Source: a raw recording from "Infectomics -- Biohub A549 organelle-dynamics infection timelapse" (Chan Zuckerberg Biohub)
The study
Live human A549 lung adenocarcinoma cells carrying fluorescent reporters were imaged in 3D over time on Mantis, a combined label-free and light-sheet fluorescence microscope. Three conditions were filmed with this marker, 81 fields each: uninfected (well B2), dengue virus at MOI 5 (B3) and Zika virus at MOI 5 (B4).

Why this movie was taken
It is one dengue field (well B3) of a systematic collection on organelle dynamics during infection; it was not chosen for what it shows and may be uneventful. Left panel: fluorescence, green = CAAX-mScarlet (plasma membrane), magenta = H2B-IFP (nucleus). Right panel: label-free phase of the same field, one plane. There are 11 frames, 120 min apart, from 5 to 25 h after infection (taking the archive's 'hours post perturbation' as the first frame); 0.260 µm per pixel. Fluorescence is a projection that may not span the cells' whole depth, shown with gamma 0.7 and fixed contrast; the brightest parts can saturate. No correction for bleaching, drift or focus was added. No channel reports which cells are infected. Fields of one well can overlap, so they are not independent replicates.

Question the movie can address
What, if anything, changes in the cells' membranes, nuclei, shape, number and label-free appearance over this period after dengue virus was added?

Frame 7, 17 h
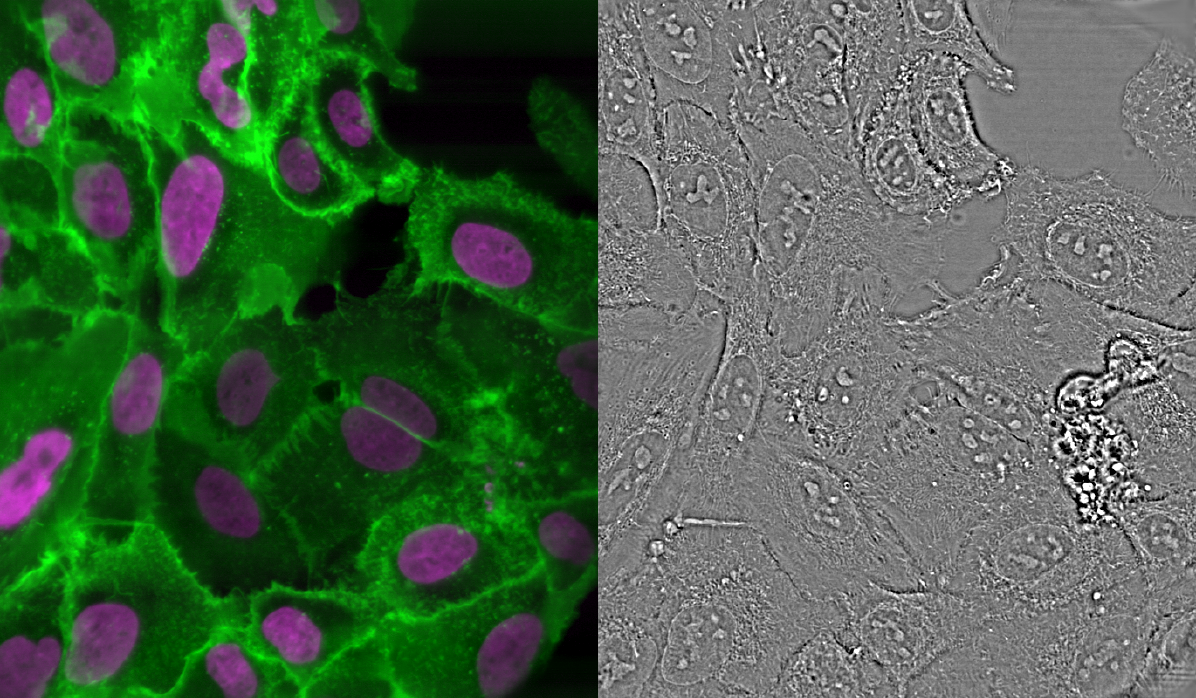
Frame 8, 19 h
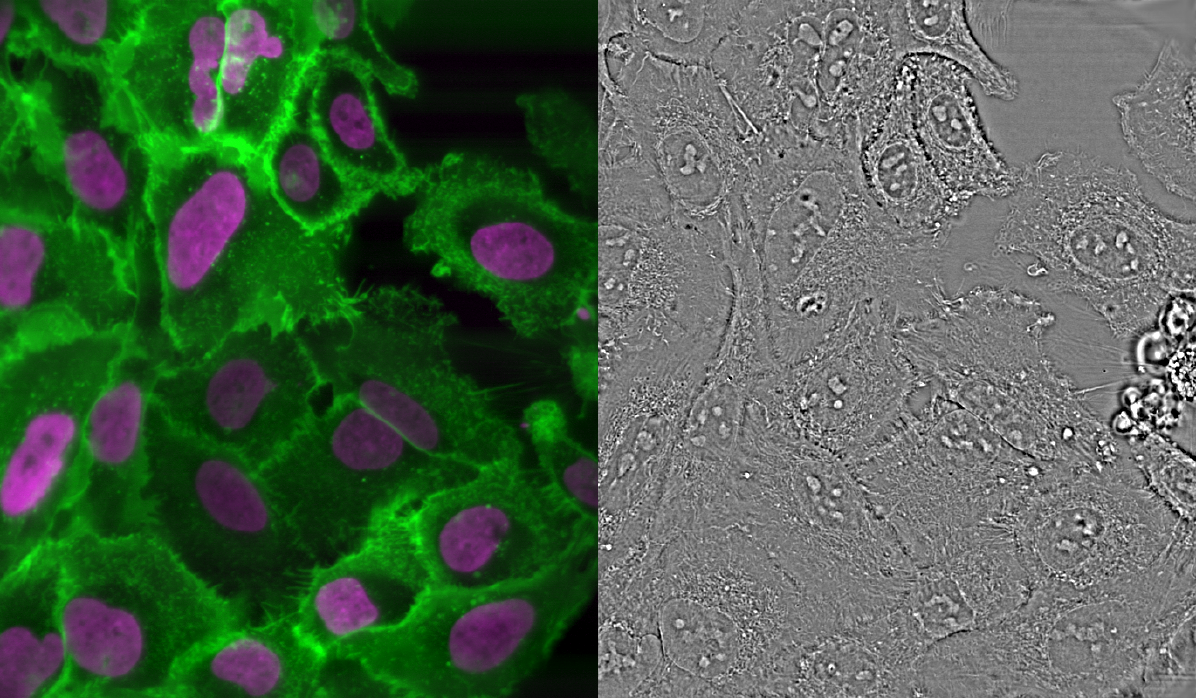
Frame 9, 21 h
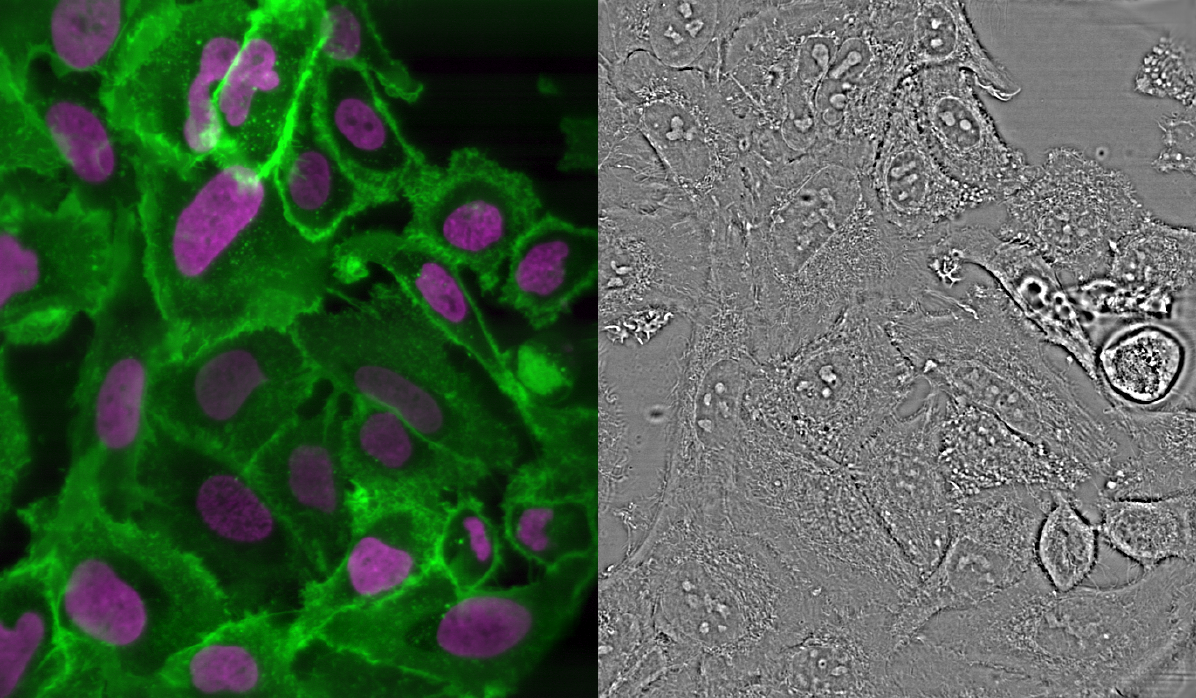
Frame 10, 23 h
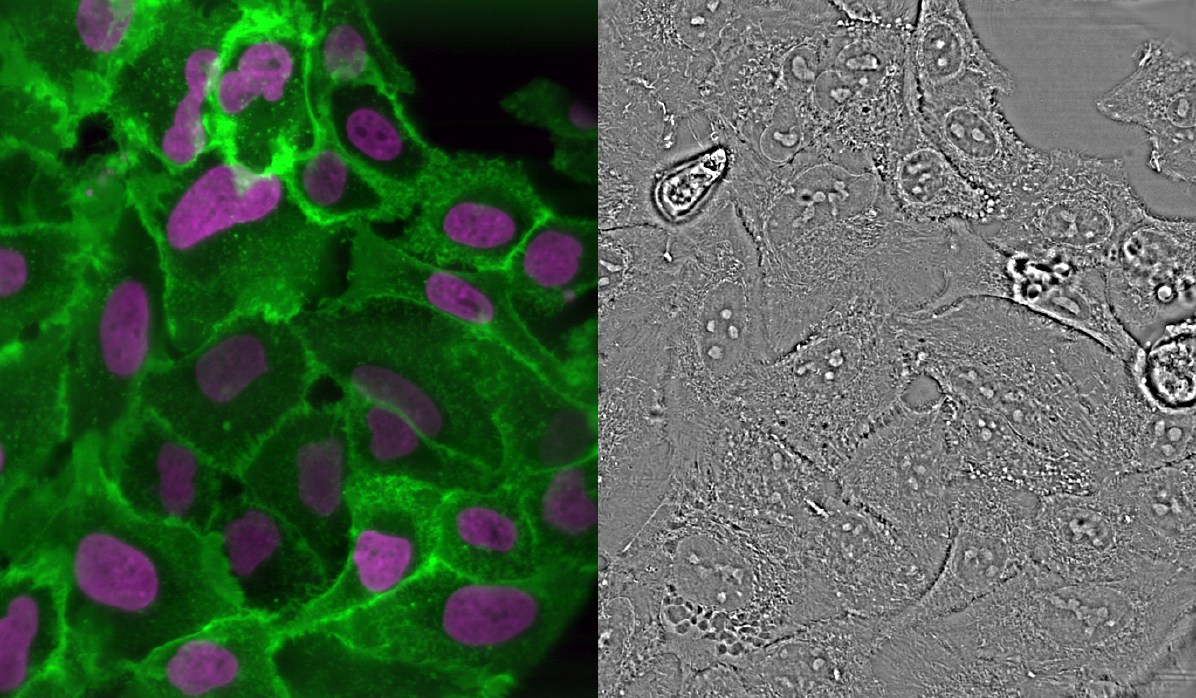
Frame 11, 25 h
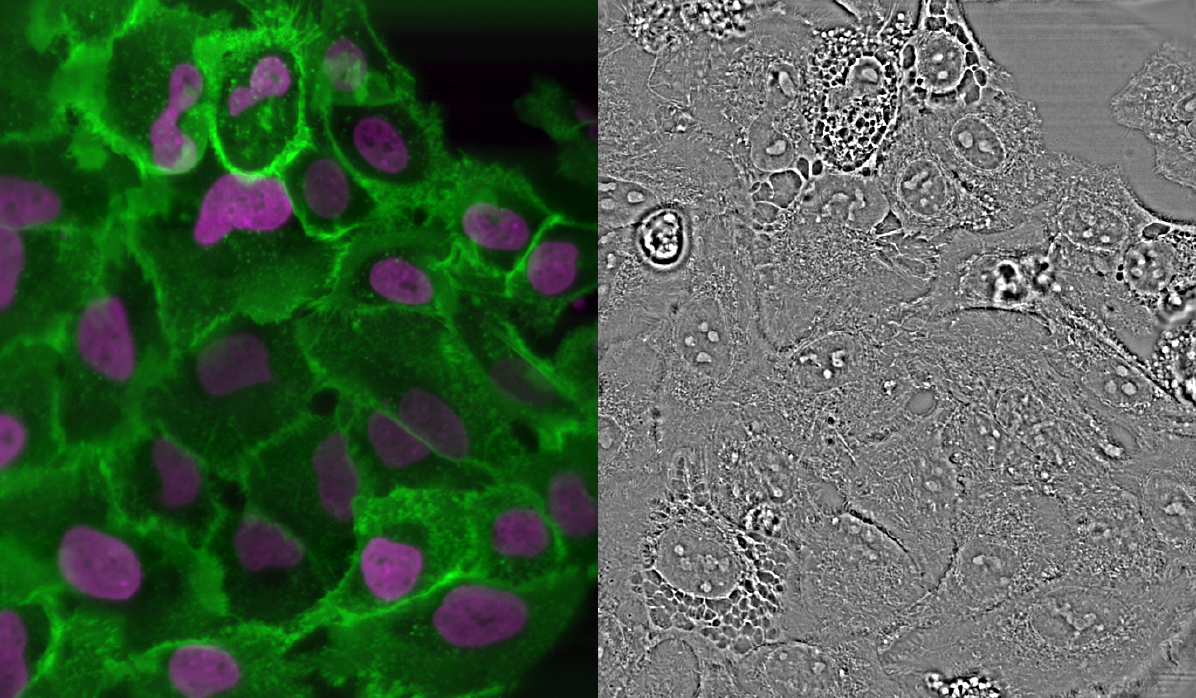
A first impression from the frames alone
Rapid, patchy vacuolation around nuclei, without obvious CAAX rims, late after dengue addition. In the lower cell, a one-sided vacuole cluster at 23 h becomes a packed collar almost encircling the nucleus at 25 h. The upper cell goes from no visible vacuoles to nearly full. Neighbours a cell away look normal. The missing CAAX rims argue against simple macropinosomes and make swollen ER or endolysosomes more likely, although thin rims could be lost in the projection. Zika is known from other work to cause ER-derived vacuoles (PMC6971992), but dengue as the cause here is inference. Two uninfected fields showed no comparable vacuoles, while another dengue field showed one such cell.

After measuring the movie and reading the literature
Sudden foamy vacuoles around nuclei, dengue well
In one film from a well given dengue virus, two lung cells that could be followed clearly filled with foam-like clear compartments around a still-intact nucleus within about two to four hours, but nothing in the film shows that these cells were infected or what the compartments are.

The cause cannot be tested in this film: there is no marker of virus, ER or lysosome, and it ends at 25 h. The one other dengue field opened did not repeat the finding.

What is seen is clear. Two cells could be followed. The lower one has no vacuoles at 19 and 21 h, a one-sided cluster at 23 h and a nearly closed collar of angular, wall-sharing compartments at 25 h; the upper one goes from none visible in the imaged plane at 23 h to almost full at 25 h. The lower nucleus keeps about its size and does not condense while the dark share of its surroundings rises from 0.022 to 0.194. Compartments are roughly 3 um across, but my size measure could favour that scale and I make no claim that size stays constant. The phase image is one plane, so no projection or averaging made the pattern; focus and display are unlikely because nucleoli stay sharp and other cells look normal.

The first account undercounts: by eye about four cells and one patch are affected, among 22 segmented nuclei, and three of these areas touch. The right-edge cell is doubtful because of debris. Absent membrane rims are also weak evidence: walls in the lower cell carry slightly more reporter than lumens, one of four control areas did too, and the upper cell showed nothing.

None of five other movies shows the same honeycomb: three uninfected, one dengue, one Zika. The Zika field has a few vacuoles in one or two cells but no collar. A ring measure separates wells late (0/83 uninfected; 15/41 and 11/37 dengue; 5/27 Zika), but it already did so before vacuoles appeared (3/167; 7/75 and 12/44; 3/61) and catches gaps and debris, so it is not evidence for a dengue effect. Both automatic vacuole counters failed their controls.

My best guess is swollen ER in a few stressed cells. Zika is known to cause ER-derived vacuoles (PMC6971992), and dengue activity in another cell line precedes this time. Endolysosomes remain possible, as do macropinosomes, which A549 cells form within hours of a drug. Adjacent affected areas and nearby debris also allow a local, non-viral cause.

The record describes no phenotype and has no paper. What is left as new is a possible dengue-well instance of a kind known for Zika, not found in a limited search. Blind scoring of all fields with ER-lumen, LAMP1 and viral-antigen labels would decide.

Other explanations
Compartment: ER about 45%, then (1) swollen endolysosomes 27%. For: clear perinuclear lumens without bright CAAX rims. Against: tight polygonal packing against the nuclear border looks more ER-like, not decisive. (2) Macropinosomes/methuosis 18%. For: A549 cells form them within 4 h of a drug; weak CAAX on walls in the lower cell. Against: no bright rims, perinuclear start, though inward traffic would be missed at 2 h steps. (3) Other, including dilated mitochondria, lipid or focus artefact, 10%; lipid is unlikely because lumens are dark rather than bright (inference), artefact unlikely for the two followed cells.
Cause, counted separately: virus-linked about 50%; non-viral degeneration, crowding, contact with debris or light damage about 50%. For non-viral: clustering, debris, 1 of 2 dengue fields. Against: 0 of 3 uninfected fields, but these are few and from one other well.

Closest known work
NEAREST OPENED: PMC6971992 (review, matching passages read): time-lapse and EM show extensive ER-derived vacuoles and paraptosis-like death with Zika, citing Monel 2017 (primary paper not available). Same: massive cytoplasmic vacuoles in living cells. Differs: Zika rather than dengue; infection and ER origin established there, not here. What is left as new is only a possible instance in a dengue-treated A549 well, with infection unshown.
PMC7508361 (passages): Zika in human myoblasts, vacuolisation and ER changes at 48 h; other virus, cell and time.
PMC9555206 (passages): Zika vacuoles in neural progenitors, reduced by heparin; other virus and cell.
PMC9640912 (passages): live dengue reporter and ER expansion in U2OS; no vacuole passage returned.
PMC10754076 (passages): Zika and dengue gather ER near the nucleus; no vacuole passage returned.
PMC9267113 (passages): drug-induced macropinocytic vacuoles in A549; no virus.
PMC8121593 (abstract only): vacuoles in monocytic phagocytes after dengue exposure; other cells.

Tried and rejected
Enclosed-minimum detector: missed most obvious vacuoles, failed its positive control. Watershed cluster counter: fired on normal cytoplasm (576 in one uninfected frame), failed its negative control. Nucleus-ring dark fraction: follows the lower cell but is not specific. At 23-25 h, spread nuclei above 0.11 were 0/83 uninfected, 15/41 main dengue, 11/37 dengue 006004, 5/27 Zika. Against using this as evidence: the wells already differed at 5-13 h, before any vacuoles (3/167 uninfected, 7/75 and 12/44 dengue, 3/61 Zika), and 006004 scores high without honeycombs; gaps, edges and debris drive much of it. Constant-size claim withdrawn (a check lacks a control and fixes the scale). CAAX-wall relation: inconclusive, one of four control boxes as strong.

